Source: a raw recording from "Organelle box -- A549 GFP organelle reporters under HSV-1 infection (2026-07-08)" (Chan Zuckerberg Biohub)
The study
Live A549 human lung adenocarcinoma cells, each well carrying one GFP-tagged organelle marker, are left uninfected or infected with mCherry-tagged herpes simplex virus 1 (HSV-1) at MOI 3 and imaged on a spinning-disk confocal. For this marker there are 32 infected fields (wells B3, C3) and 18 uninfected control fields (wells A3, D3).

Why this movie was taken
It is one infected field, well C3, from a systematic collection; nobody chose it for what it shows. Four panels show the same field. Top left: GFP-TOMM70, mitochondrial outer membrane (maximum projection, which may not span the cells' whole depth). Top right: label-free phase, one plane, reconstructed from brightfield. Bottom left: the virus's mCherry, which fills infected cells, one plane. Bottom right: Hoechst (DNA), one plane. There are 7 frames, at 0, 3, 6, 9, 12, 15 and 18 h after virus was added; 0.351 µm per pixel. Cells can move, divide or detach unseen between frames. Fluorescence is shown at fixed contrast with gamma 0.7; the brightest parts can saturate. Bleaching, drift and focus are not corrected.

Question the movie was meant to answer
Over 18 h after virus is added, what, if anything, changes in the mitochondria, cell shape, viral mCherry signal and nuclei, and when?

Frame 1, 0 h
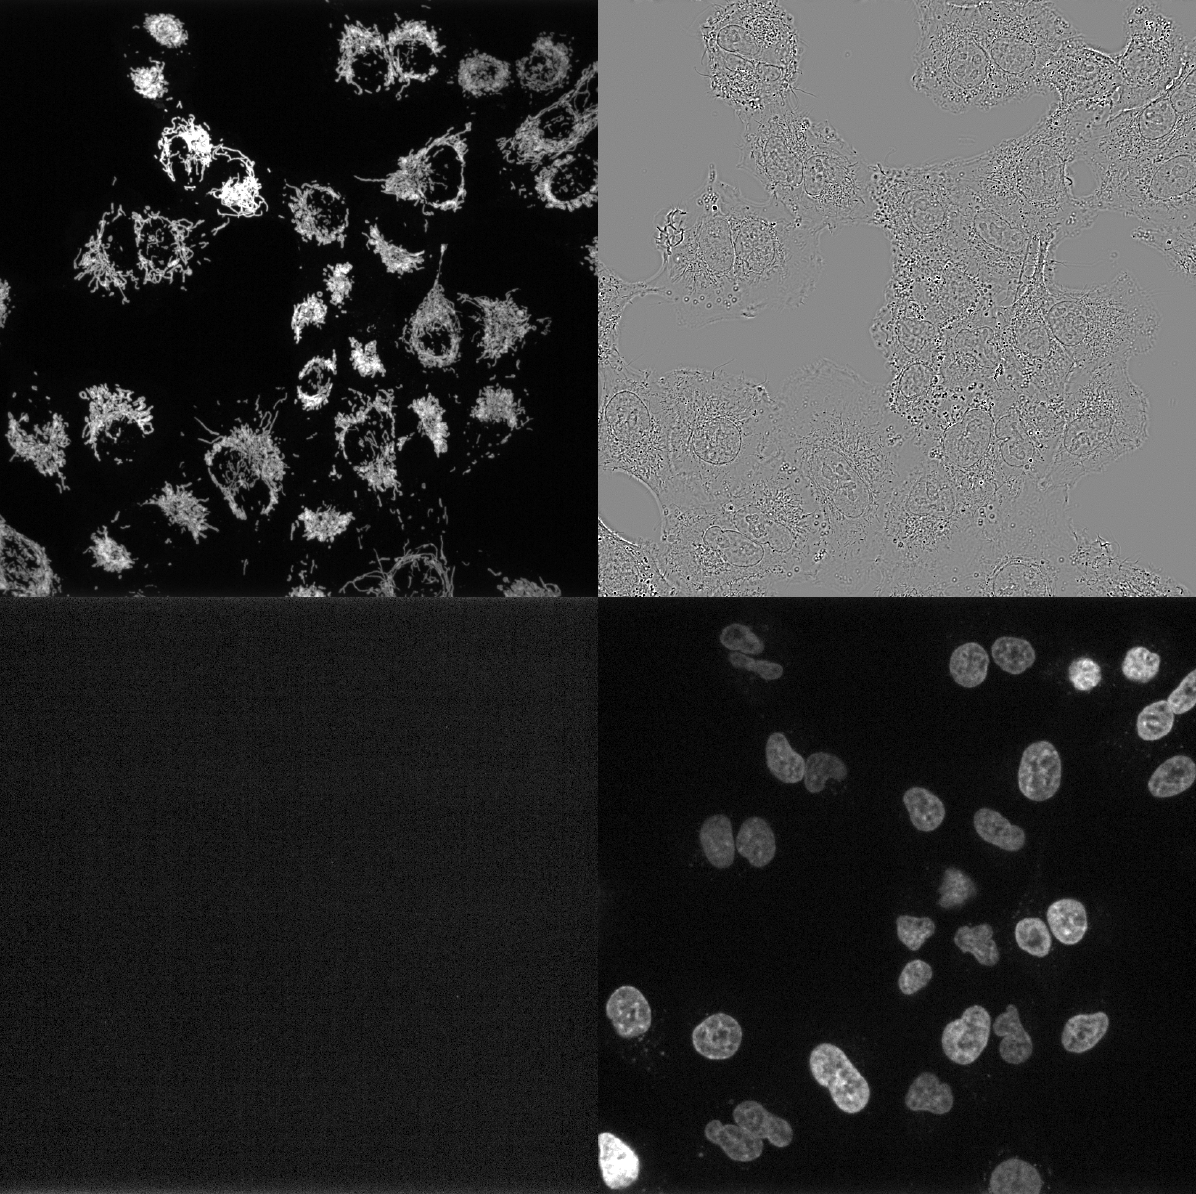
These A549 cells are spread, adherent lung carcinoma cells. Their mitochondria supply ATP and metabolites and host innate signalling, and TOMM70 sits on the outer membrane as a receptor for imported proteins, so its GFP tag outlines the organelle. Mitochondria normally fuse, divide and travel along microtubules. From other work, HSV-1 delivers its DNA through nuclear pores, transcribes and replicates it in the nucleus, pushes host chromatin aside and remodels the cytoskeleton. The experiment asks when such takeover reaches mitochondria, nuclei and cell shape; mCherry reports viral gene expression, not entry.

At 0 h, the cells look uninfected. No cell shows mCherry above background, as expected before the virus has had time to make protein. Most cells hold mitochondria as threads and short tubules massed around or beside the nucleus, with some reaching outward; a neighbouring pair is much brighter, probably from higher tagged-TOMM70 expression. The cells lie flat in connected islands with thin margins, and many are rich in granules that may be lipid droplets or vesicles. Interphase nuclei are mostly oval with textured chromatin, but several are already lobed or indented, and Hoechst brightness varies between cells. Such irregularity therefore cannot later be credited to infection by itself.

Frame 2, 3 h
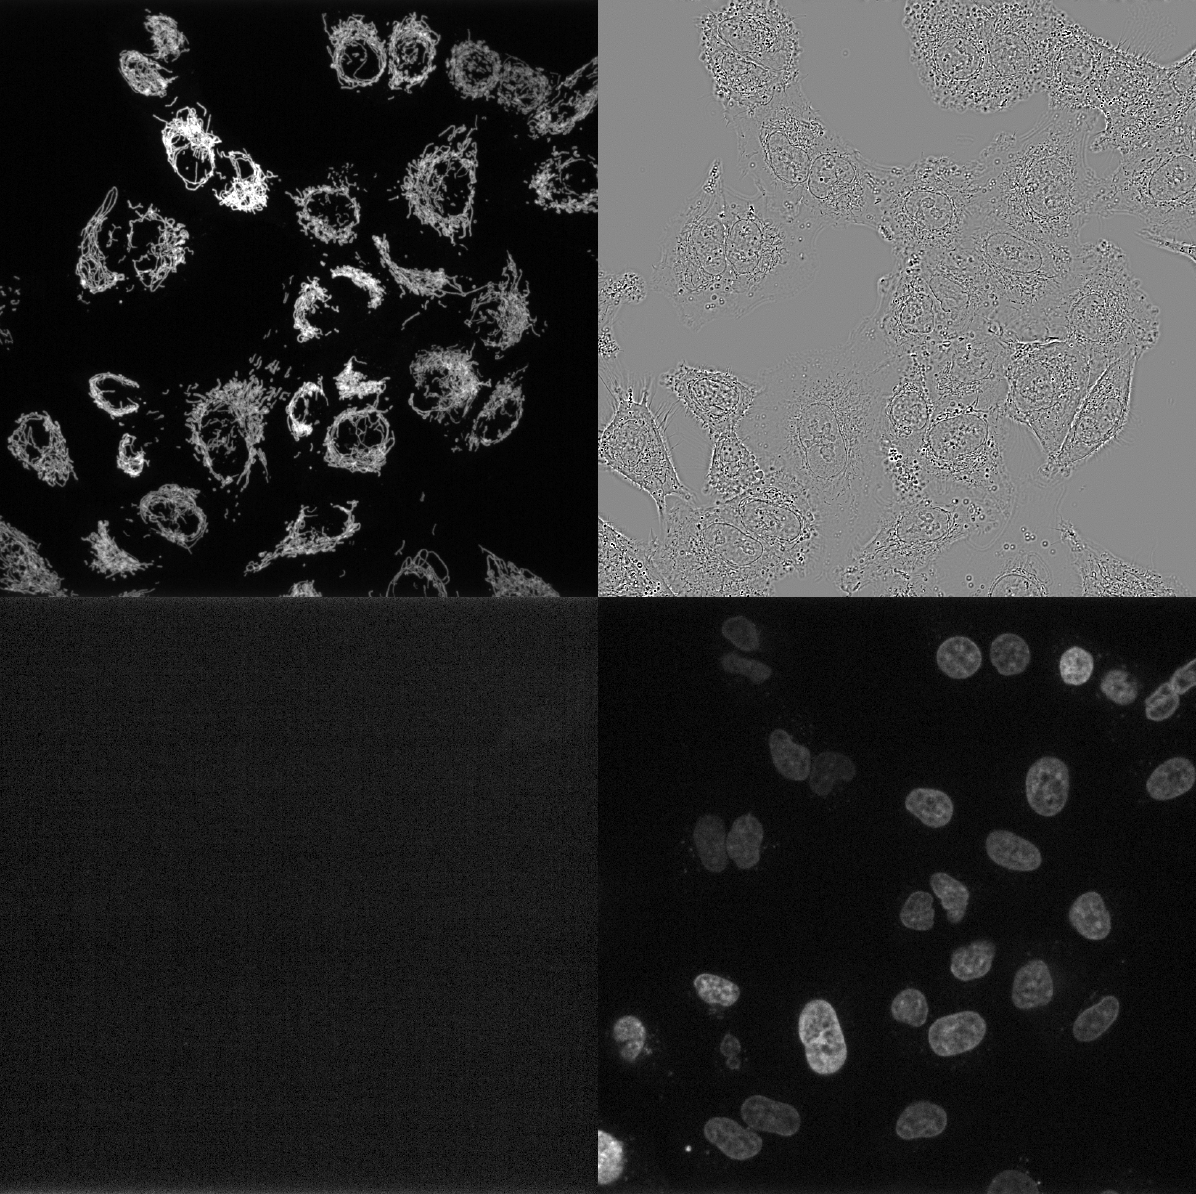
Viral protein is only just detectable: one cell in the upper-right cluster carries a faint mCherry veil with a cell-shaped edge, while every other cell stays at background. Yet mitochondria have already reorganized. In many cells the dense clumps have opened into longer, better separated tubules that curve around the nucleus, while others keep compact crescents. Connected mitochondrial length rises from about 11 to 13.5 µm. Three uninfected fields show no consistent lengthening, so early infection favouring fusion or spreading along microtubules is likelier than recovery from handling. In fibroblasts, HSV-1 also elongates mitochondria before late damage (PMC11045090).

Several lobed nuclei, notably the lower-left pair, are now smoother ovals, so that irregularity was partly reversible, perhaps as cell tension relaxed. Chromatin stays textured, with no clear viral replication compartment; the first mCherry-positive cell has rimmed, banded nuclei, but some banding was there at 0 h. Hoechst is generally dimmer, as in uninfected fields, so infection is not the reason.

Cells have moved and reshaped: some at the left and right edges are narrower, with sharper margins and thin processes. At lower left, two small cells with bright, compact mitochondria occupy the place of one spread cell. One nucleus holds only about an eighth of the other's Hoechst signal in this plane, so an equal division explains them poorly; an incoming or damaged cell is also possible.

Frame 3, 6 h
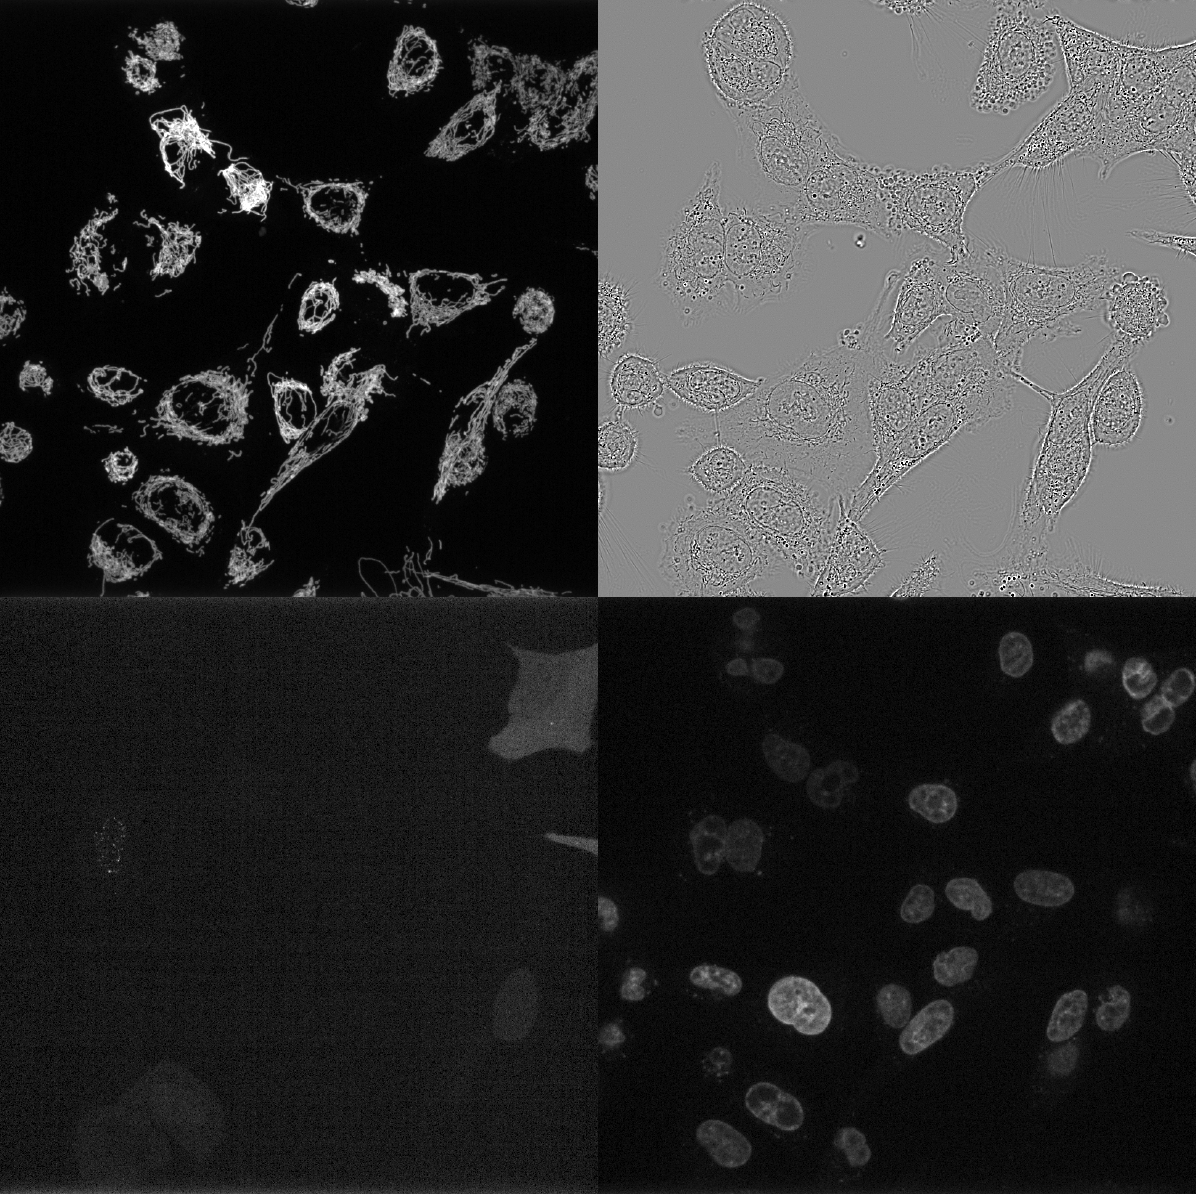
More cells have begun making viral protein, but the takeover is not synchronous. mCherry covers roughly a tenth of the cell area. It fills a contracted cluster at upper right, which includes the first faint cell of 3 h, and is faint in a rounded cell at lower right and in two neighbours at lower left, which still form two lobes parted by a notch. In the left-hand pair, one cell instead shows about a dozen small puncta over its nucleus, perhaps nuclear viral assemblies.

Chromatin is being reorganized: several nuclei now have bright rims and dark hollows, including one of the faintly positive lower-left cells and some without clear mCherry. Viral replication compartments displacing host DNA would produce this, and could precede detectable reporter, but focal plane also matters.

The cells are pulling in their margins, opening gaps and leaving fine retraction fibres; some round up, one with blebs, while others stretch. Covered area falls from 70% to 62% of the field, whereas uninfected cells keep spreading, so infection probably drives this even in retracting cells that still lack mCherry.

Mitochondria are at their longest so far, with connected lengths near 16 µm against about 11-12 µm in uninfected fields. They stay tubular even in the brightest positive cells and align in long bundles within elongated cells, so early infection goes with lengthening rather than fragmentation.

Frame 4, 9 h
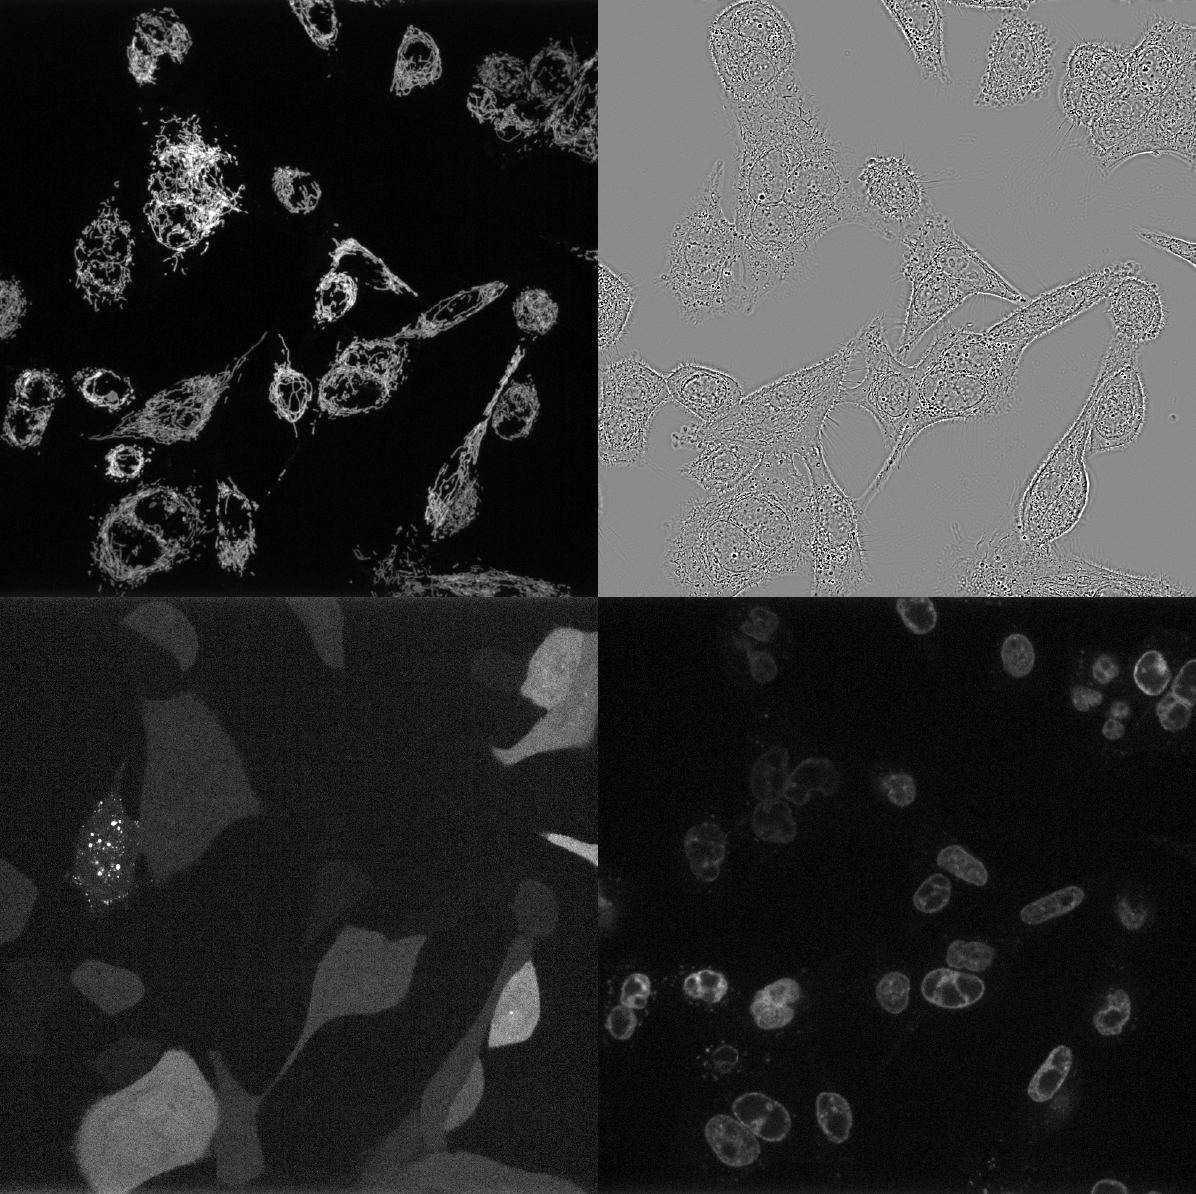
Viral gene expression has spread to most cells. mCherry now fills them at widely different levels, and the lower-left pair that was faint at 6 h is among the brightest. The punctate cell adds diffuse mCherry; its puncta are more numerous, about twice as large and extend beyond the nucleus, so purely nuclear assemblies now look less likely.

Some infected cells may be fusing. The lower-left nuclei, in two notched lobes at 6 h, lie together inside one evenly filled outline. The strongly TOMM70-tagged pair, probably with a neighbour, forms a three-nucleus body. The central cell also holds two nuclei, one hollow and one still textured, under even mCherry, so it may be fused or already binucleate. HSV-1 glycoproteins can fuse membranes, but tight overlap is not excluded.

About half of the nuclei now have dark hollows inside bright chromatin rims, well above the share with dark regions in uninfected fields, strengthening the case for replication compartments. A clearly negative cell near the top keeps textured chromatin.

Mitochondria have shortened into segments in the three-nucleus body and the bottom-right cell, perhaps through more fission. Elongated cells retain long tubules; one stretched without detectable mCherry, so shape change does not need visible reporter.

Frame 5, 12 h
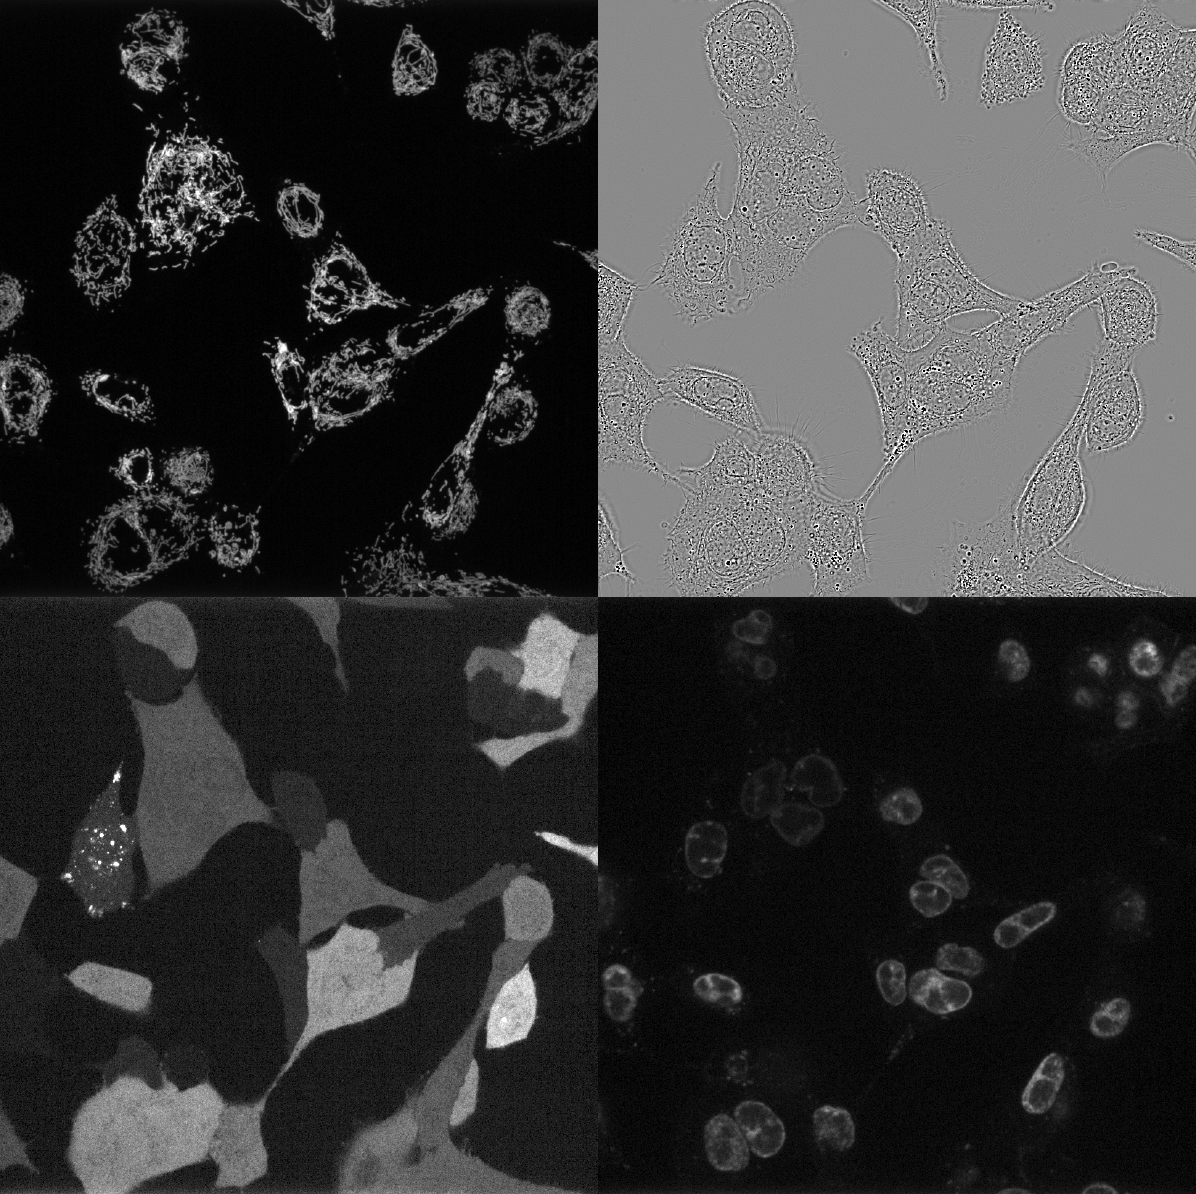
Viral gene expression keeps climbing in most cells and still differs between neighbours. The central cell, with its large hollow nucleus and a smaller second one, brightens about fourfold. Sharp mCherry steps where cells abut, as in the top-left pair and the upper-right cluster, show that contact alone does not mix cytoplasm. Even mCherry around the three nuclei therefore strengthens the case for fusion. Two cells above the centre now also share one outline and level, including an arm that was at background at 9 h, perhaps another fusion.

Mitochondrial shortening is more widespread, with connected lengths down from about 13 to 11 µm: the three-nucleus body holds scattered segments, and elongated cells have lost many long tubules, with compact clumps at some ends. More fission or loss of microtubule support could explain this.

The three nuclei look larger and dim inside their Hoechst rims, and the elongated cells' nuclei have clear hollows, newly so in the right-hand one, consistent with replication compartments displacing chromatin.

Retraction has stalled: cells cover the same share of the field as at 9 h. The stretched left-hand cell has probably rounded up while still almost mCherry-negative. In the punctate cell, puncta now also gather at its tips, favouring cytoplasmic vesicles or assemblies over purely nuclear ones.

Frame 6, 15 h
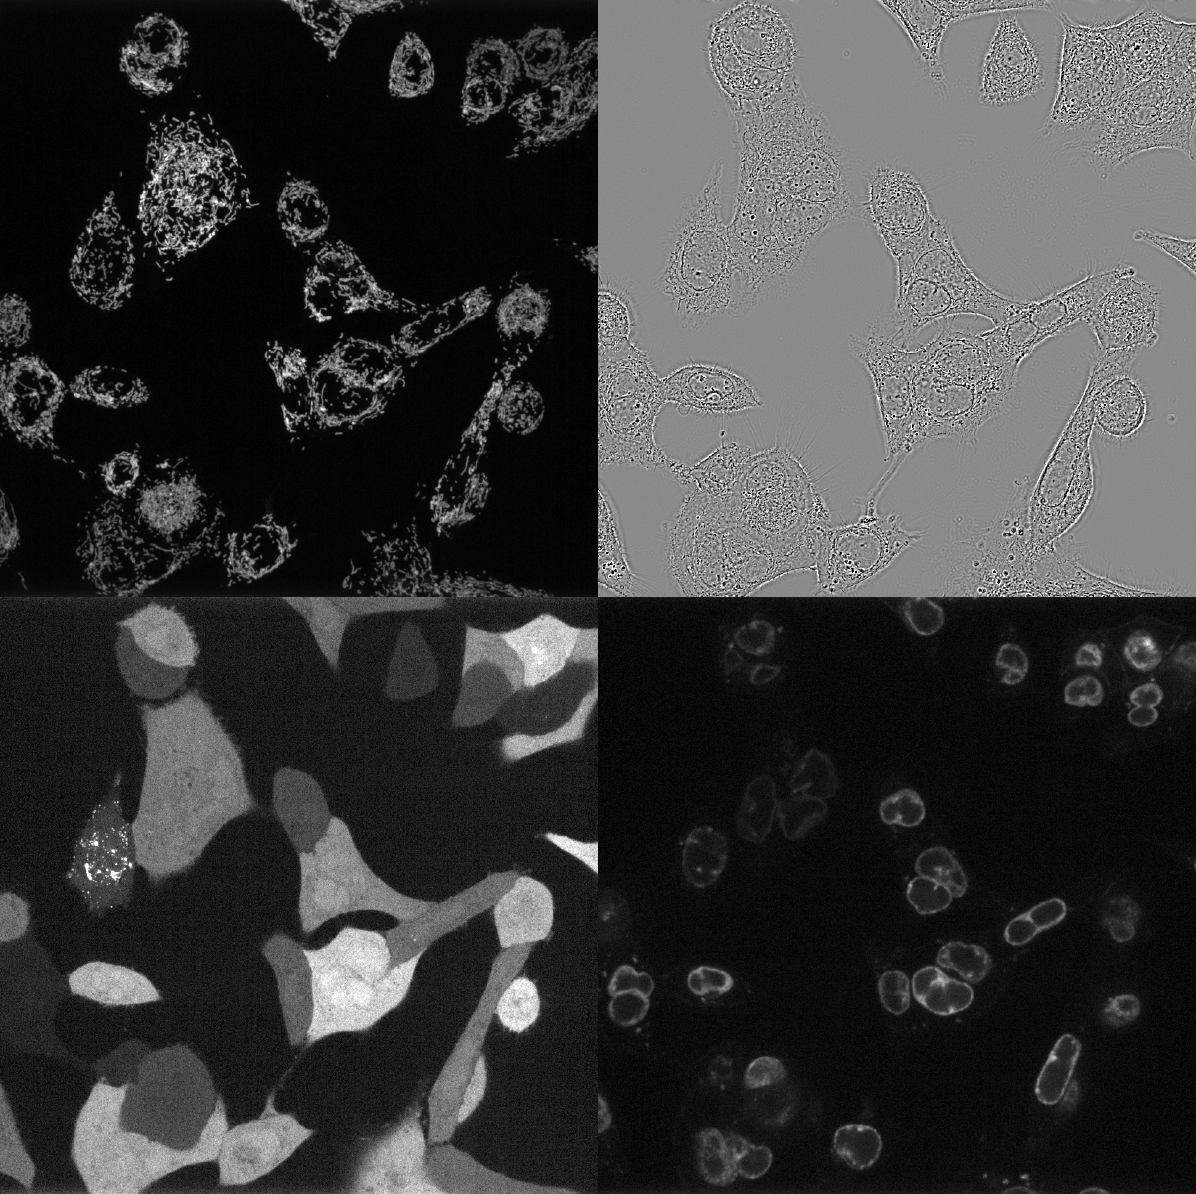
Most cells are now deep in viral gene expression, with mCherry over almost four fifths of the cell area, and late starters are catching up: the triangular cell at the top, mCherry-negative at 12 h, is now faintly positive. In the brightest central cell, mCherry is slightly higher over both nuclei than in the cytoplasm, suggesting some nuclear accumulation.

Host chromatin has been pushed further outward. Most nuclei are now thin Hoechst rims around dark interiors, while nuclei in uninfected fields stay filled. The lower-right elongated nucleus has lost its internal partition, as if growing replication compartments merged, or because the plane shifted. A very dim left-edge cell also has hollow nuclei, so reporter level is a poor guide to nuclear remodelling.

Cells keep reshaping without a further net loss of covered area. The three-nucleus body has shrunk and drawn back from its right-hand neighbour, though it still abuts the punctate cell; the central cell's tail has thinned to a thread, and a spindle cell at right has rounded. At lower left, the late-starting cell that had rounded up has probably spread over the fused body, yet keeps a sharp mCherry edge, so it has not fused. Mitochondria are mostly short segments, continuing the earlier trend. In this plane the punctate cell's puncta have mostly left its tips and gathered around the nucleus, consistent with mobile cytoplasmic vesicles.

